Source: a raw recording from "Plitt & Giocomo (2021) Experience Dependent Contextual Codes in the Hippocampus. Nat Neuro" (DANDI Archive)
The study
Head-fixed mice run along virtual-reality linear tracks whose appearance is blended between two extremes (morph 0 and morph 1), while hippocampal CA1 neurons are imaged through an implanted cannula. 'Rare morph' mice trained largely on the extremes; 'frequent morph' mice saw all morphs equally often. The study asks how prior experience shapes how CA1 represents position and context.

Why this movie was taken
It is one of many sessions collected to compare these groups; the excerpt was not chosen for its content. Awake female rare-morph mouse R4 (CaMKII-cre), CA1 pyramidal cell layer, two-photon imaging of GCaMP6f in excitatory neurons (brighter when calcium rises). Left: fluorescence. Right: same field, rise above each pixel's clip median divided by local noise; active cells are bright spots, fine speckle is noise. The median uses the whole clip, so steady brightness does not show on the right. 140 frames, 0-44.95 s, about 0.32 s apart (5 raw frames averaged, then smoothed over neighbouring frames; rigidly aligned). Scale not recorded; the view may be rotated or mirrored. Lap 64 (morph 0) 2.8-11.2 s; lap 65 (morph 0.5) 22.8-30.9 s; lap 66 (morph 1) from 41.6 s past the end. No reward. Mean speed per 2 s was 18-73 cm/s, lowest at 20-22 s.

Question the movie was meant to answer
Which CA1 cells are active, and when, relative to laps, track position and track morph?

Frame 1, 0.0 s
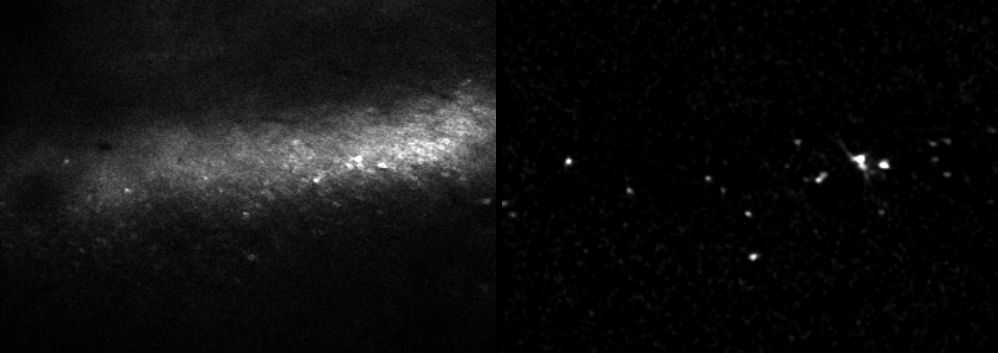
The CA1 pyramidal layer crosses this field as a sloping band of packed excitatory cell bodies, probably because the flat imaging plane cuts a curved layer; the dim flanks are likely the neighbouring dendritic layers, oriens and radiatum. CA1 pyramidal cells receive input from CA3 and entorhinal cortex, and inhibition keeps most of them quiet at any moment. In other work, place cells fire in bursts at particular positions, and changing the context can make the active set remap. Each burst opens voltage-gated calcium channels, and GCaMP6f reports the calcium with a quick rise and a decay over several hundred milliseconds, so brightness trails spiking. The experiment asks whether the active set follows position, track morph or both.

The mouse is now between laps, 2.8 s before lap 64, and activity is sparse, with about a dozen cells above baseline among a far larger population. The strongest cell, near the layer's edge, lights up its soma and tapering processes, so calcium is raised in its proximal dendrites too, probably by a burst with back-propagating spikes. A close neighbour is nearly as active, and others are scattered along and outside the band. One frame cannot show when these transients began, or whether they relate to the track.

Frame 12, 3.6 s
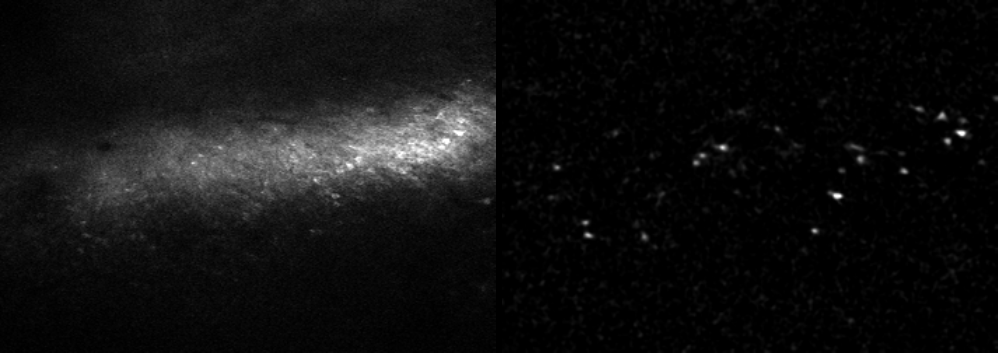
The active set has turned over as the mouse passes from the gap between laps into lap 64, on the morph 0 track. The dendrite-lit cell's processes lose their signal within about 1.3 s, but its soma fades only over some 3 s. That is longer than one GCaMP6f decay, so it probably kept spiking for a while. Meanwhile a second group fires before the lap: three cells in and just outside the layer brighten by 1.3-1.9 s, hold to 2.3 s, then fall together by 2.9 s, a drop fast enough for spiking simply to have stopped.

Activity is low at 2.9 s, just after lap onset, and by 3.6 s a largely different group is active. It includes a bright cell at the layer's edge and small clusters within the layer, some already faint at 2.9 s. These could be place cells with fields near the track start, but visual onset, speed or chance could also explain one entry. The starts of laps 65 and 66 offer a test.

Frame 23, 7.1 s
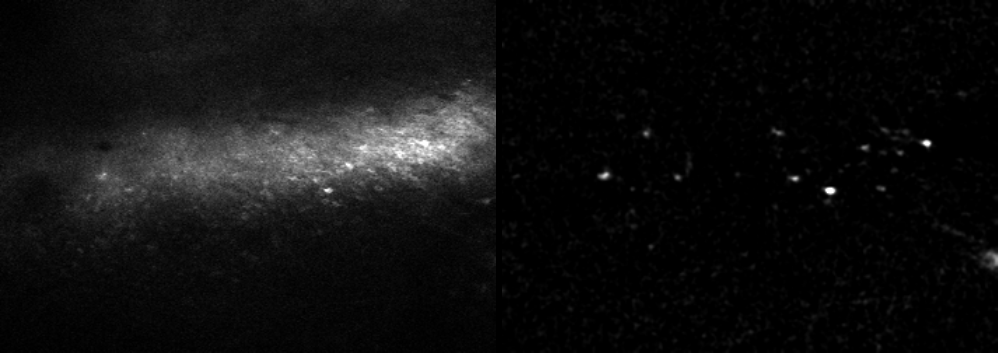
The early-lap group falls silent and smaller sets of cells replace it in turn as the mouse reaches about mid-lap on the morph 0 track. Activity is still broad at 4.2 s, with largely different members from 3.6 s, then thins sharply by 4.9 s. One cell beyond the layer's edge lights its soma and a short process at 4.2 s, then fades over about 1.5 s. Another, at the layer's dim end, peaks near 5.8 s, and a third rises at 6.5-7.1 s. Staggered firing like this fits a place-cell sequence, but one lap cannot separate position from elapsed time or chance.

The bright edge cell of 3.6 s dims by 4.2 s, and an immediate neighbour is fully lit by 4.9 s. That neighbour's fluorescence peaks near 5.2 s, dips by 5.8-6.1 s and climbs again by 7.1 s, so it fires in at least two bouts, perhaps across a broad field. Outside the layer, a large diffuse structure and thin processes brighten together between 5.2 and 5.8 s, probably the dendrites and partly out-of-focus soma of one neuron, though its type is uncertain.

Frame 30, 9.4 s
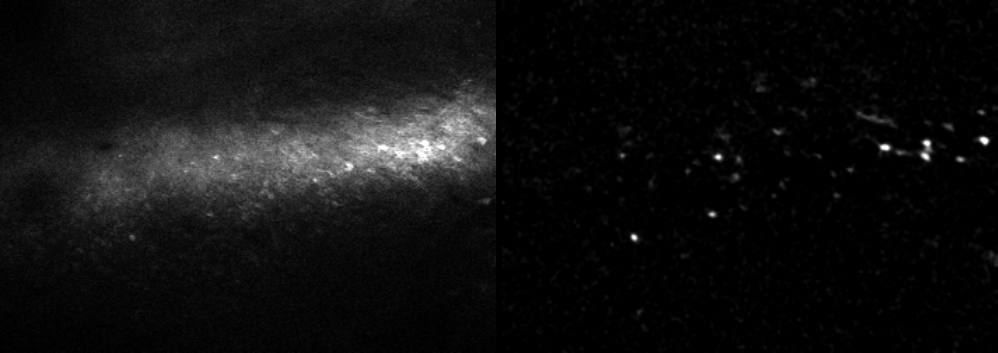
The population hands over to a new active set in the second half of lap 64. The edge cell that had been active since about 4.9 s stays bright through 7.8 s and is dark by 8.4 s, so its roughly 3 s of activity ends abruptly. That fits the animal leaving a broad place field, or inhibition silencing the cell.

As it stops, others start at staggered times. A mid-layer cell appears at 7.8 s, peaks near 8.4-8.7 s and fades by 9.4 s. At the layer's bright end, a soma active since about 6.5 s stays lit although the thin processes nearby dim by 8.4 s. The soma beside it joins at 8.4-8.7 s, another farther along climbs steadily from 8.4 s, and one more flares at 9.1-9.4 s. These overlapping onsets add to the case for a sequence, which only a later lap can confirm.

The large structure outside the layer fades slowly from 7.1 s. Its ring-like soma at 7.1-7.4 s is probably GCaMP-filled cytoplasm around a dark nucleus.

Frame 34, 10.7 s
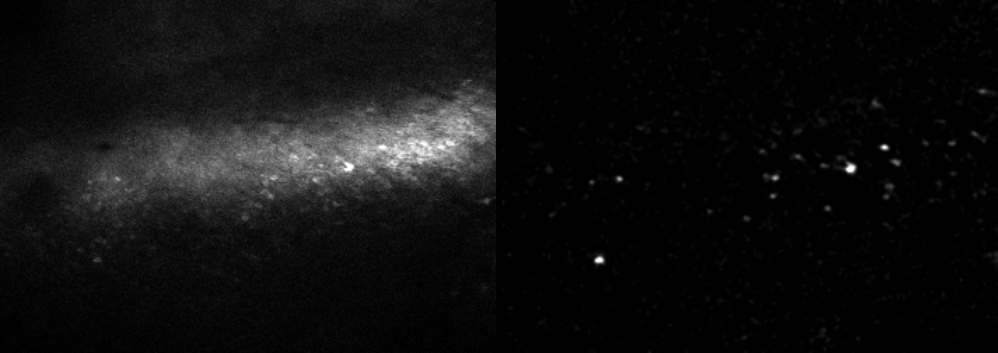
The active set turns over again as the mouse nears the end of lap 64 (11.2 s), with cells starting and stopping at different times. At the layer's bright end, a close pair of somata is clearly fading by 9.7 s and faint by 10.0 s, and the cell farther along follows by 10.3 s. Another soma there stays strong through 10.3 s and is weaker at 10.7 s, although its adjoining processes have mostly dimmed by 10.3 s. Thin dendrites probably clear calcium faster than a soma because of their high surface-to-volume ratio.

Meanwhile a cell toward the layer's lower edge, faint at 9.4 s, is bright by 9.7 s and still strong at 10.7 s, with short neighbouring processes lit too, so it probably keeps firing. A second cell flares more briefly, peaking near 10.0 s. Beyond the layer, one active cell falls silent by 10.3 s while another climbs from 10.0 to 10.7 s.

The late starters could have fields near the track end, but changing speed or chance could also explain them; lap 65 can test this.

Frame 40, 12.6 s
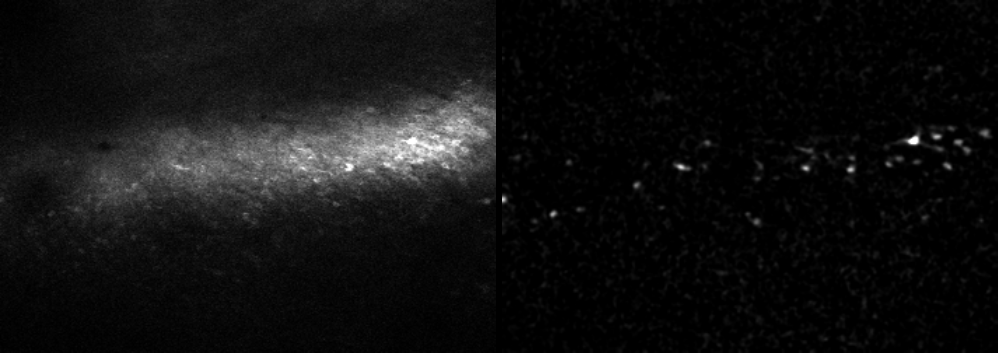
The population moves from its end-of-lap set to a new one as lap 64 ends (11.2 s), so firing does not stop with the track. The lower-edge cell active since 9.7 s stays bright through 12.0 s and clearly weakens by 12.3 s. Its spiking probably continued briefly past lap end, although slow calcium decay could account for part of the tail. The late climber beyond the layer dims at 11.3 s and is nearly gone by 11.6 s, as expected if it stopped firing near the track end.

Two cells at the layer's dim end light by 11.3 s, and one outlasts the other. At the bright end, a soma climbs from 11.6 to 12.6 s, with tapering processes becoming clear last, so calcium probably builds in its proximal dendrites during repeated bursts. Several neighbours join from 12.0 s. Separately, a thin process outside the layer, probably a dendrite, is lit from 11.3 to 12.3 s.

This between-lap group could reflect the track's disappearance, the animal's behavioural state or chance; the gap after lap 65 offers a comparison.

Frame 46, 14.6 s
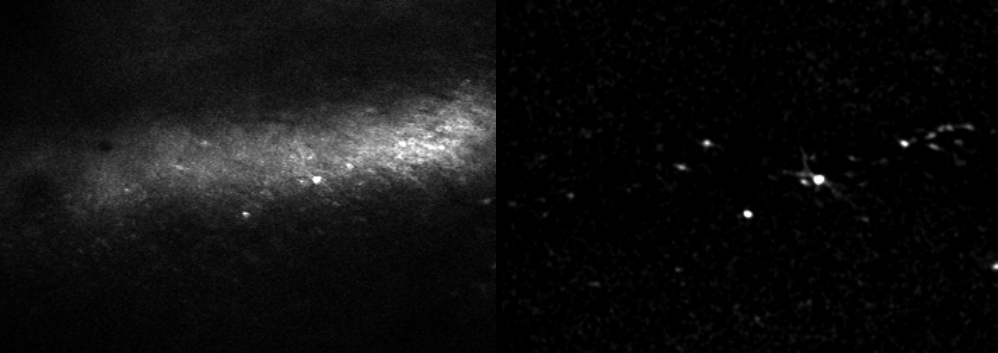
The between-lap activity shifts from many weakly active cells to a few strong ones, still with no track running. At the layer's bright end, the leading soma fades from 13.3 s and is almost dark by 14.2 s. The cell touching it rises from 12.9 s, overtakes it by 13.6 s and is still lit at 14.6 s, so these are two neurons firing in overlapping succession. Other somata there peak around 13.3-13.6 s, then dim together. An elongated spot, which I earlier took for part of the leading cell's processes, outlasts that soma and so probably belongs, at least partly, to another cell.

Beyond the layer, one soma ignites by 13.6 s and stays bright. It is the soma that fired until just before lap 64 and then stayed dark throughout that lap, so it may prefer the gap to the track. At the layer's lower edge, another goes from faint at 13.9 s to intense at 14.2 s, with processes on opposite sides clear by 14.6 s. These are probably basal and apical dendrites filled with calcium by a strong burst. This cell too was probably lit before lap 64 and silent on the track. Because the animal keeps running, locomotor state, elapsed time or distance run could organise this firing; one gap cannot separate them.

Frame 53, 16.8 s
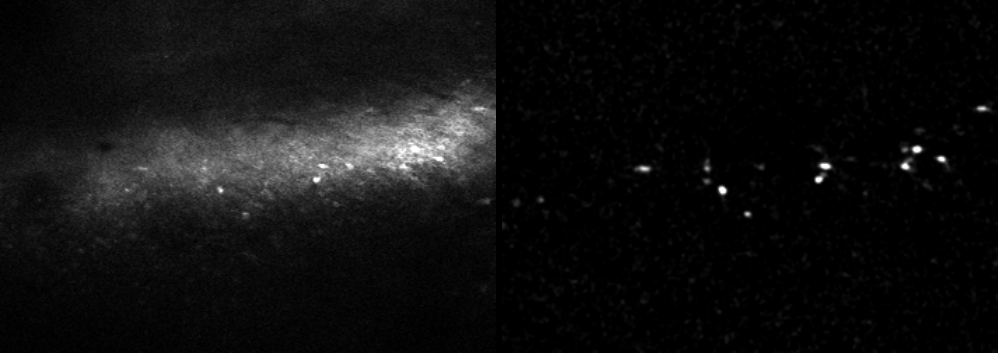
Between laps, CA1 passes activity from the earlier strong bursters to a new, broader set of cells, so turnover continues with no track running. The lower-edge cell's processes dim from 14.9 s and are almost gone by 15.5 s, while its soma stays bright and shrinks only gradually through 16.8 s. This again fits faster calcium clearance from thin dendrites, although weaker continued spiking could also keep the soma lit. The cell beyond the layer fades over the same period, and a beaded chain at the bright end, probably a dendrite or several neurites crossing the plane, is gone by 16.2 s.

A mid-layer cell ignites by 15.2 s with a short process, then declines from 16.2 s. Its neighbour, faint at 15.2 s, is intense by 16.2 s with a process pointing out of the layer. By 16.8 s several bright-end somata and one beside the fading burster have joined. Such staggered starts show that sequence-like firing alone is not evidence for coding of track position.

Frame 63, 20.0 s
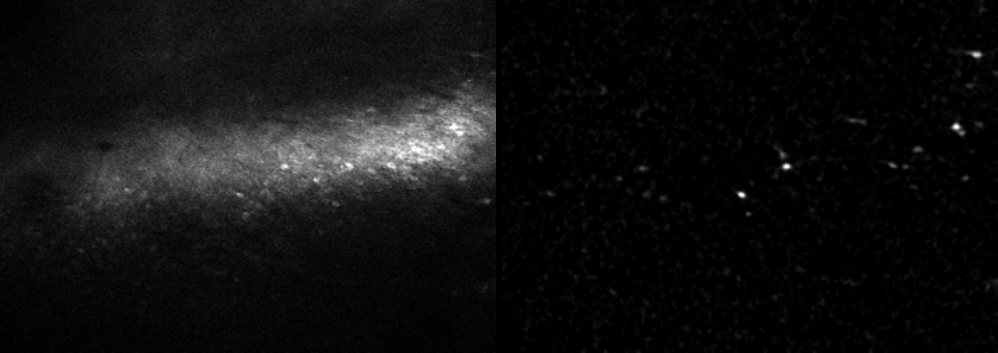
CA1 thins its active set late in the gap between laps, from many cells at 17.5-17.8 s to about four strong ones by 19.1 s. The long-lasting lower-edge burster finally drops to a faint signal by 17.5 s, and the mid-layer pair fades out by 18.4 s.

At the bright end, one soma dims as its close neighbour takes over by 17.5 s. Other cells nearby keep their positions, so this is a handover between neurons. The new cell and another long-active soma stay bright through 19.1 s, then fade together by 20.0 s. Loss of shared excitation or stronger inhibition could end both, as could coincidence. A cell nearer the layer's upper edge is briefer, lit with a short process at 17.5-17.8 s and gone by 19.1 s.

A soma just beyond the layer, lit since 19.1 s, is already past its peak by 20.0 s, while a mid-layer soma with a process and a bright-end soma are newly active. The thinning precedes the slowest running (20-22 s); deceleration may contribute, but speed here is too coarsely known to tell.

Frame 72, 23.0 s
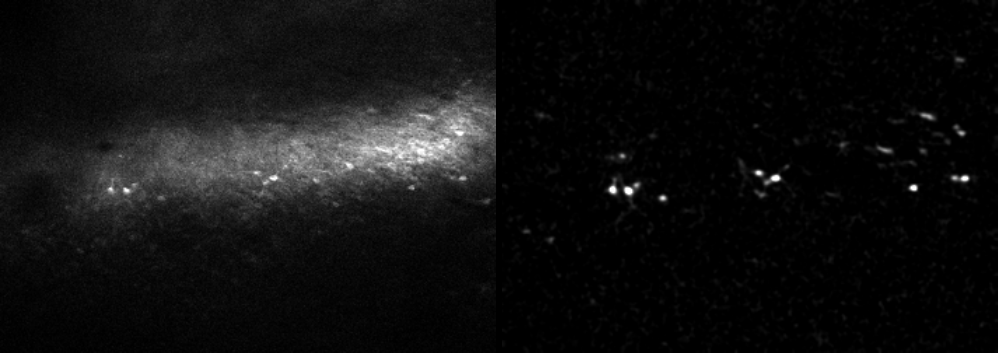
CA1 falls to its quietest point in this gap, then re-engages a new population before lap 65 starts at 22.8 s. The two strongest cells of 20.0 s are nearly dark by 21.3 s, leaving mostly faint cells during the slowest running. Lower excitatory drive at low speed is a likely cause, but activity is already rebounding by 22.0 s, so speed need not explain it all.

The first recruits are scattered, and several dim-end cells lit at 22.0 s have faded by 22.6 s. Meanwhile two pairs of somata, one at the dim end and one mid-layer, become intense. Fine branches below the dim-end pair are clearer by 23.0 s, probably dendrites loading with calcium during bursts. A bright-end soma strengthens from 21.3 s, peaks around 22.0-22.6 s, then weakens.

Because these cells light before the lap, track onset probably did not trigger them, although frame smoothing blurs timing slightly. Activity was low just after lap 64 began but is high here, so onset has no uniform effect on overall activity.

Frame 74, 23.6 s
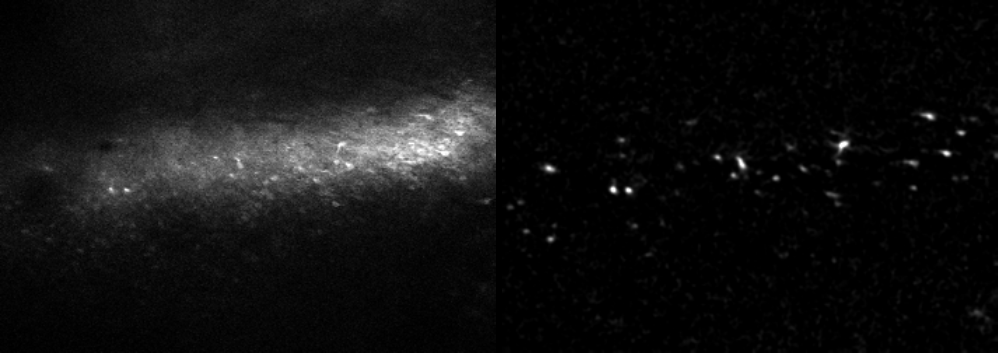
CA1 swaps its pre-lap group for a new one within the first 0.8 s of lap 65, on the intermediate (morph 0.5) track. In the mid-layer pair, one soma dims by 23.3 s and the other by 23.6 s, and several lower-edge cells at the bright end also fade, as expected if their spiking stopped near lap onset. The dim-end pair outlasts them although its fine branches are nearly gone by 23.3 s.

Meanwhile a mid-layer cell, barely visible at 23.0 s, lights its soma and radiating processes by 23.3 s and strengthens, so a burst is probably loading its proximal dendrites. An elongated structure beside the fading pair brightens as they dim, so it probably belongs to a different neuron. A dim-end soma and several weaker cells join by 23.6 s.

These recruits are candidates for track-start fields, but visual onset or acceleration could also drive them. Turnover near onset recurs from lap 64, but with largely different cells: at matched times after the two onsets, population activity is almost uncorrelated (about 0.1 or less). Track onset alone therefore does not call up one fixed group.

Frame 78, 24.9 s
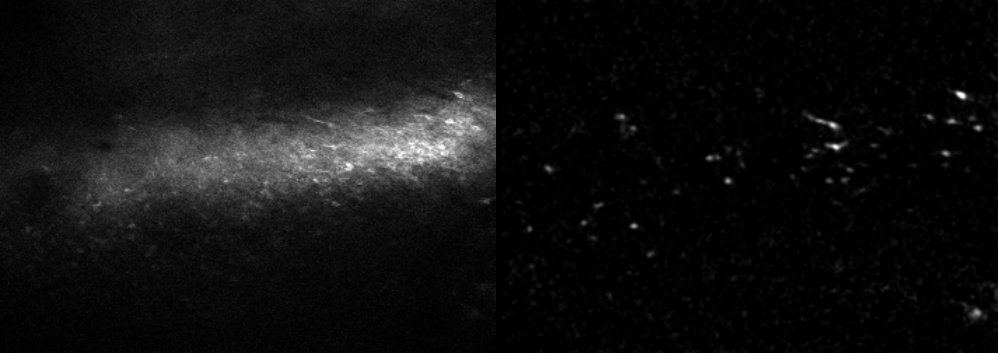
CA1 keeps replacing its active cells over the first 2 s of lap 65, and onset recruits drop out while others are still joining. The dim-end pair is already weak by 23.9 s and nearly dark by 24.3 s. The mid-layer cell's radiating processes fade by 24.3 s, and the strongest signal passes from its soma to an adjacent elongated spot. Other cells stay in place, so this is probably a neighbour taking over rather than tissue shift, although a process of the same cell remains possible.

At the bright end, one soma peaks at 23.9-24.3 s and weakens by 24.9 s, while another near the upper edge ignites at 24.6-24.9 s. A soma nearer mid-layer lights together with a long process pointing out of the layer, probably a dendrite loaded by bursting.

Well outside the layer, a large diffuse structure brightens by 23.9 s and stays lit. It lies about five soma widths from lap 64's, so it is probably a different neuron. The cells in the layer are also mostly not those of lap 64 at the same track positions. The morph 0.5 track may be calling up a different map, though lap-to-lap variability could do the same.

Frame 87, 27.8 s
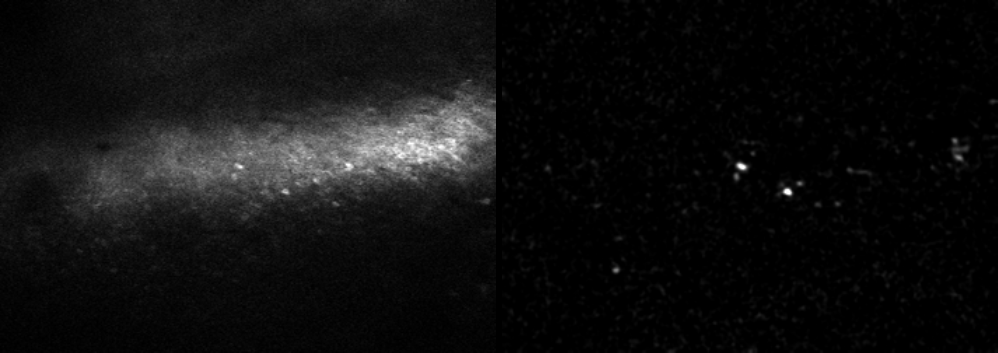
CA1 replaces nearly its whole active set in mid-lap 65, then narrows to two dominant cells by 27.8 s. The soma with the long process is largely dark by 25.9 s, while a spot near that process's outer end lasts to 27.2 s, so it is probably another cell. The upper-edge cell and the diffuse structure outside the layer are gone by 26.5 s.

Successors start at staggered times. A tapering bright-end cell builds from 25.2 s and fades by 27.2 s, a lower-edge cell flares from 25.9 s and peaks near 26.5 s, and a bright-end pair stays strong from 26.5 to 27.2 s. By 27.8 s these are faint or gone, while each of the two dominant mid-layer somata has overtaken an immediate neighbour. Adjacent neurons can thus fire in succession.

The brief transients fit narrow place fields, but could reflect elapsed time. Lap 64 thinned earlier, about 2 s in against 5 s here, so the lull does not mark a fixed time after onset.

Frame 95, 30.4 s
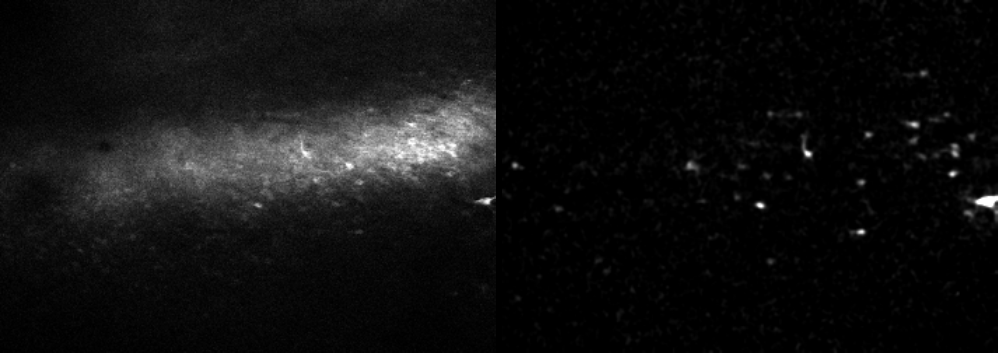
CA1 stays sparse until about 29.4 s, then recruits a broad new set in the last second or so of lap 65 (ends 30.9 s). Of the two dominant mid-layer cells, one weakens by 28.8 s while the other lasts through 29.4 s and is faint by 30.1 s, so they fall silent separately. A bright-end soma fires between them, strong from 28.8 to 29.4 s, and a lower-edge cell, first seen at 29.4 s, is intense by 30.1 s.

The largest response comes from a cell just outside the layer, cut off by the field's edge: barely lit at 29.4 s, it is bright by 29.8 s and still rising at 30.4 s. Such a climb suggests a strong burst, perhaps with a dendritic plateau, which in other work can create place fields (PMC12483510), although a large somatic signal alone does not prove a plateau. By 30.4 s a mid-layer soma lights with a process, probably a dendrite.

These late starters could mark track-end fields. They are mostly not lap 64's late cells: about four recur, no more than expected by chance, so the two tracks may engage different cells at their ends as well.

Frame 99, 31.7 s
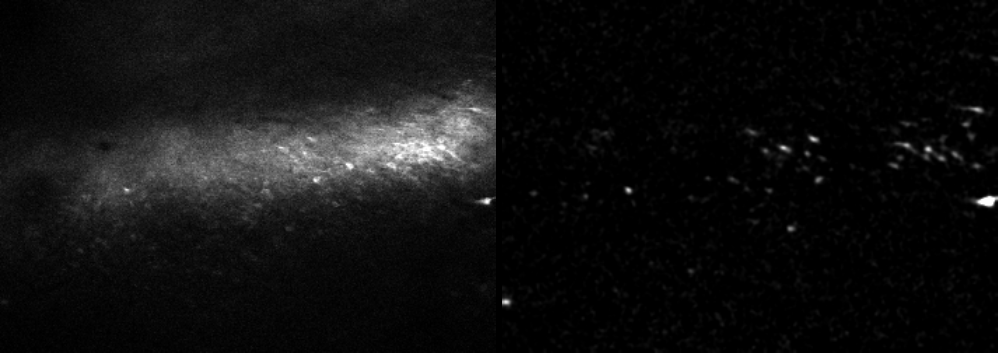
CA1 hands over from its late-lap set to a between-lap set as lap 65 ends (30.9 s), much as after lap 64. The lower-edge burster is already weak by 30.7 s, and a cell farther outside the layer is nearly gone by 31.4 s. The mid-layer cell loses its process by 31.4 s and its soma is faint by 31.7 s, again suggesting quicker calcium clearance from the dendrite. A bright-end soma with an arching process peaks around 30.7-31.0 s, then declines.

From 31.0 s, several bright-end somata and thin processes brighten together, joined by mid-layer cells and, by 31.7 s, one dim-end soma. Bright-end recruitment shortly after lap end recurs from the first gap, but population activity at matched times since lap end is uncorrelated between the two gaps. The resemblance therefore lies in how many cells join and where, rather than in a fixed ensemble.

The cell cut off by the field's edge is at its brightest at 30.7-31.0 s and has lost about a quarter of that rise by 31.7 s, while the fine branches beside it fade faster. Its strongest firing probably ended around lap end, and a large calcium load prolongs the signal.

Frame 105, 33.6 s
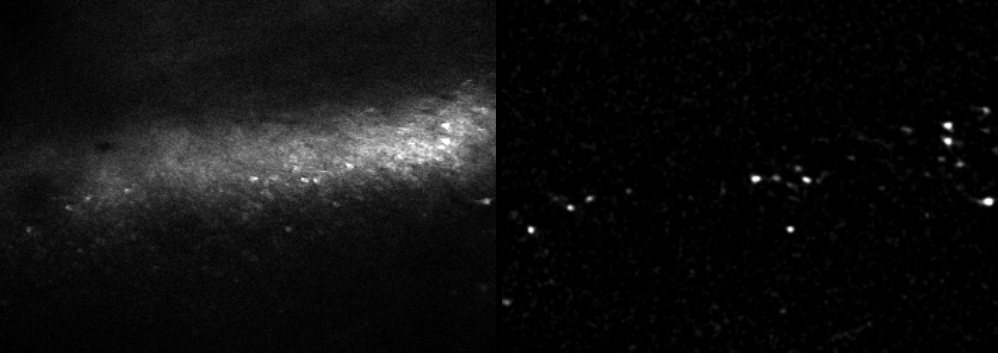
CA1 again condenses its post-lap activity from many weak cells into fewer, stronger ones, about 2-3 s after lap end, a timing similar to the first gap. The bright-end group peaks near 32.0 s and is mostly faint by 32.7 s. Two adjacent somata there then climb together from 33.0 s and are intense by 33.6 s, probably through shared input, although coincident firing is possible. The repeated swell makes a post-lap state or distance run since the track plausible, but the cells are mostly different: about five of the 15-17 bright-end cells active in each gap by this stage are shared, little more than chance predicts.

Elsewhere the turnover is staggered. As the upper mid-layer cells fade, a lower-edge soma ignites by 32.3-32.7 s and weakens by 33.6 s, while another farther along is still building. At the dim end, one soma dims as others take over.

The cell cut off by the field's edge has lost about 70% of its peak rise by 33.6 s, falling smoothly with a time constant near 2 s. The fall slows slightly around 33.3-33.6 s, when its process is faintly visible again, so a little renewed spiking is possible, but slow clearance of a large calcium load explains most of the tail.

